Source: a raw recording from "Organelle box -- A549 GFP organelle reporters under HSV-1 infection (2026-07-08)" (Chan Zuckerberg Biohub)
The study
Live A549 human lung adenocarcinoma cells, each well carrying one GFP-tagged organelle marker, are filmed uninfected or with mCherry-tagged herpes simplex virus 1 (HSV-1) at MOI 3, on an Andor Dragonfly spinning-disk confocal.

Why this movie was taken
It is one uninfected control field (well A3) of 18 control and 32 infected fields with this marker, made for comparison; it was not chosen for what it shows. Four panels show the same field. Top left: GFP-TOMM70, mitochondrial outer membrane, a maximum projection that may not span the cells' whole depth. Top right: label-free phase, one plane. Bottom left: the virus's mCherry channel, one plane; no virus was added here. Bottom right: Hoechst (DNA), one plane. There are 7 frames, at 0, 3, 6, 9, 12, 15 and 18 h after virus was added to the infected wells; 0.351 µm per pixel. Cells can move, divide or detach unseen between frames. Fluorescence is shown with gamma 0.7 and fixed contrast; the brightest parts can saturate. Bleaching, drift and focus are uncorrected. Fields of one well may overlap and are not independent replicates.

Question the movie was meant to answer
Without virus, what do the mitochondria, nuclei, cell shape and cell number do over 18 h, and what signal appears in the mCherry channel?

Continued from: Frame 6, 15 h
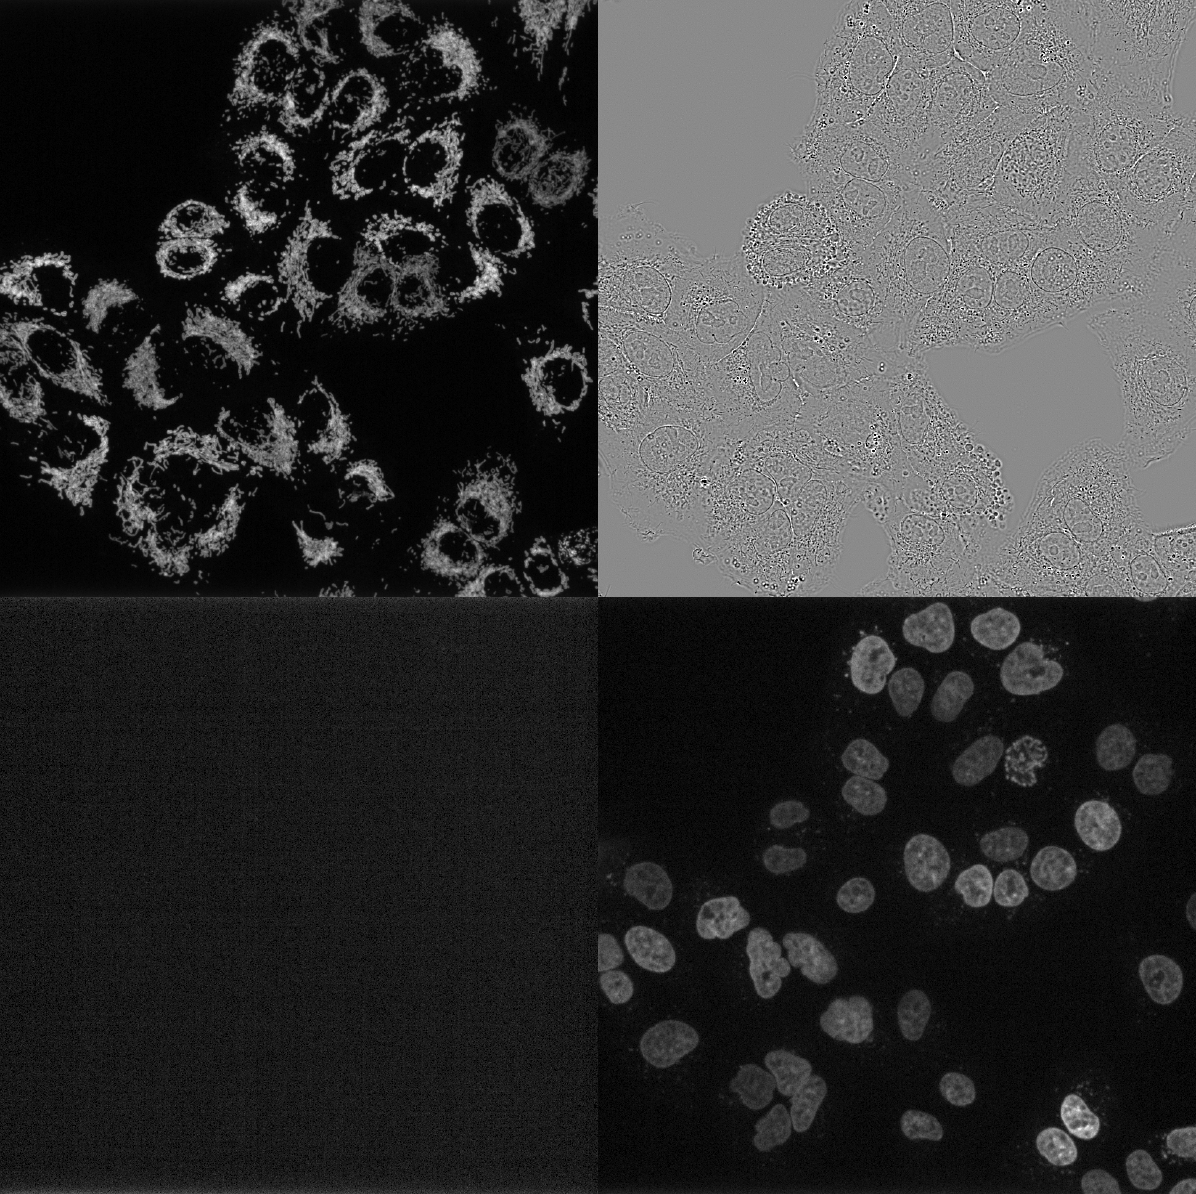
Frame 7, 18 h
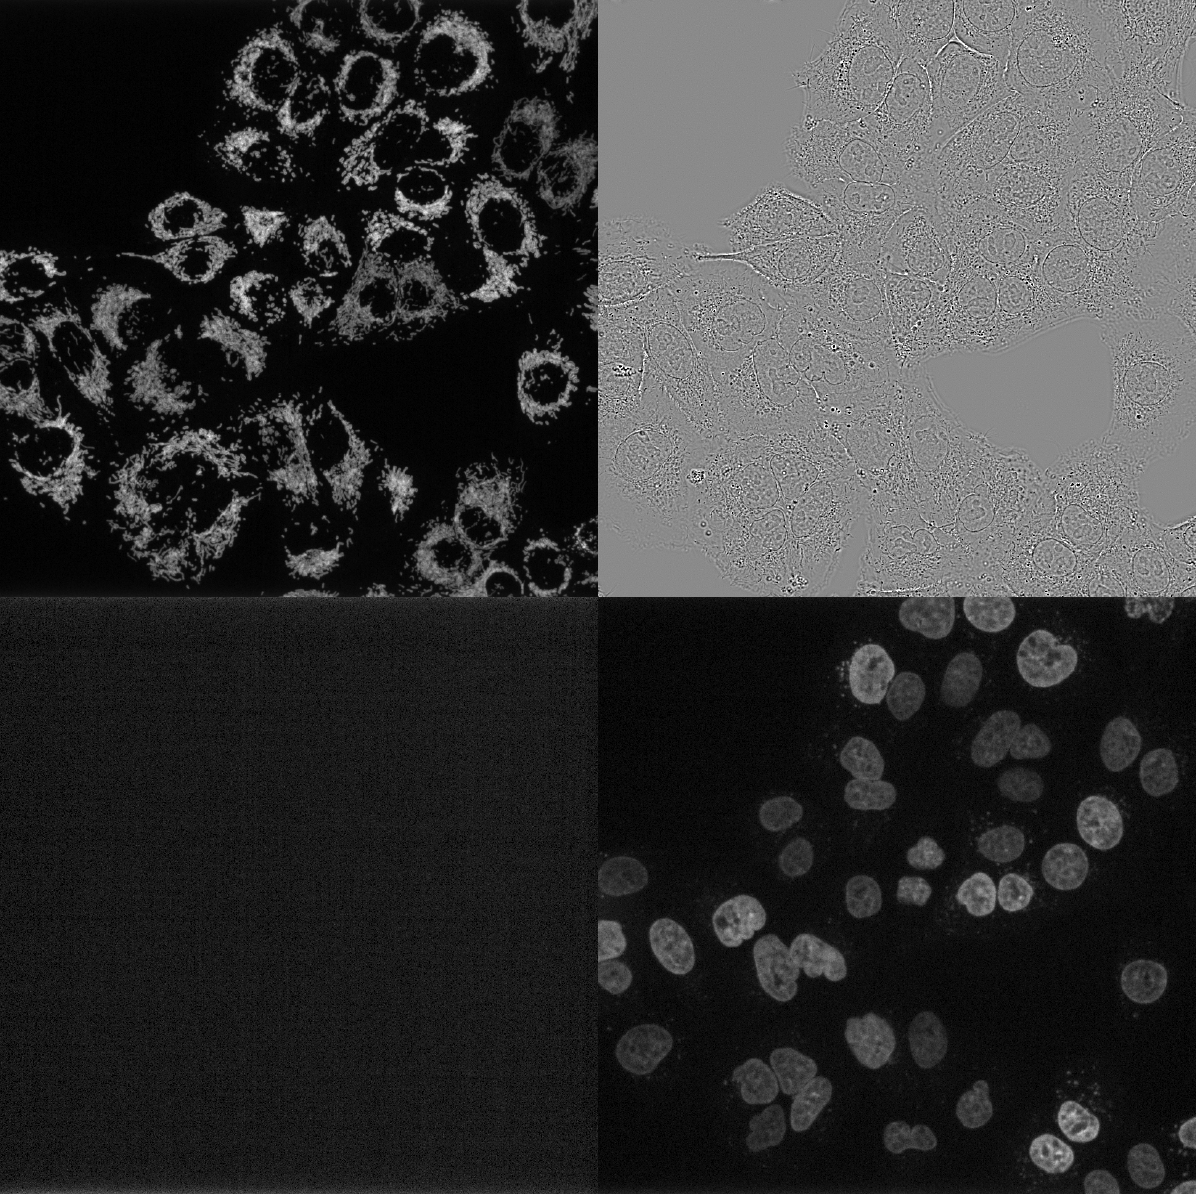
Proliferation continues without visible cell death: the prophase cell has completed mitosis unseen, leaving two small nuclei beside its persisting neighbour, each with its own mitochondria. In the same island, a large nucleus has been replaced by two small, bright, irregular ones with separate mitochondrial clusters, so that cell probably divided too.

The two compact cells have spread into angular shapes and lost the beads from their margins, as expected if these were blebs that retract once a cell adheres. Their nuclei now cover about 150 and 140 µm², against 80 to 90 at the start, so they have flattened, grown or both. One has extended a tapering process, with mitochondria along its base, so their rounding was reversible rather than a step toward death. The lower daughters have lost their beaded margins and spread smoothly, fitting transient blebbing, though both nuclei are now strongly lobed, one nearly dumbbell-shaped.

About 47 nuclei are visible, against about 35 at the start, despite exchange at the field edges; no clear mitotic figure remains. Mitochondria still vary between short rods, tubules, rings and crescents without population-wide fragmentation. mCherry has stayed at background throughout, so this field shows no detectable autofluorescence or spillover resembling a viral signal.

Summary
These uninfected A549 cells grew, divided and spread within epithelial islands. Between divisions, their GFP-TOMM70-marked mitochondria lay around or beside the nucleus as rings and crescents of rods and tubules. For division, cells condensed their chromatin, rounded up on retraction fibres and dispersed their mitochondria, and each daughter then regathered its share around its own nucleus. Two cells had rounded at 3 h, and daughter pairs had replaced them by 6 h. A prophase cell at 6 h had given two nuclei by 9 h. Cells in prometaphase, metaphase and probable late division at 12 h had given interphase products by 15 h, and a prophase cell at 15 h had divided by 18 h. Several other divisions fell between frames and are inferred from paired nuclei. The islands merged further, and cell-free substrate fell from about a third of the field to under a fifth. Two compact cells with beaded, probably blebbing, margins repeatedly domed and flattened, then spread by 18 h. No cell was clearly seen to die.

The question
The movie answers clearly for this field, but only partly for uninfected cells in general. Visible nuclei rose from about 35 (0 h) to about 47 (18 h), although movement across the field edges prevents a division rate. Mitochondria changed with the cell cycle, without population-wide fragmentation or collapse; the projection and 3 h interval hide finer dynamics, and TOMM70 does not report function. Nuclei stayed smooth, textured or lobed apart from mitotic condensation (3, 6, 12 and 15 h); their Hoechst signal fell to roughly half, which bleaching, dye loss or focus could explain. Cells stayed spread, except for mitotic rounding and reversible doming. Another control field of this well did contain a cell that blebbed all over with punctate mitochondria (6 h), followed by debris (9 h), probably a death, so the absence of death here is not general. mCherry showed only background at every time, in the single plane recorded, whereas an infected field filmed identically showed clear cell-filling mCherry by 9 h.

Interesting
1. Chromatin condensed while mitochondria still formed a crescent (6 h) or ring (15 h), whereas rounded cells had scattered them (3 and 12 h). Dispersal may therefore follow condensation. I am moderately sure, because few cells were caught and none was followed continuously. Imaging every minute, with CDK1 or DRP1 inhibited, would test it.

2. The two compact cells showed no division, but their nuclei grew from about 80-90 to 140-150 µm² as they spread, and the beads around their margins had gone by 18 h. The beads lay outside the mitochondria and resembled those on a dividing cell (12 h) and new daughters (15 h), so they are probably membrane blebs on young daughters slow to adhere. The change is clear; its cause is a guess, and flattening alone could widen the nuclei. Faster imaging with membrane and cell-cycle reporters would help.

3. Four nuclei in the lower cluster became enclosed by what looks like one mitochondrial shell, with few mitochondria between them (15 and 18 h). Sister cells may polarize mitochondria outward, away from their shared contacts. Phase shows boundary-like lines meeting between the nuclei from 9 to 18 h, which makes shared cytoplasm after failed cytokinesis less likely but does not exclude it. A membrane marker and photobleaching of a cytoplasmic protein would distinguish these.

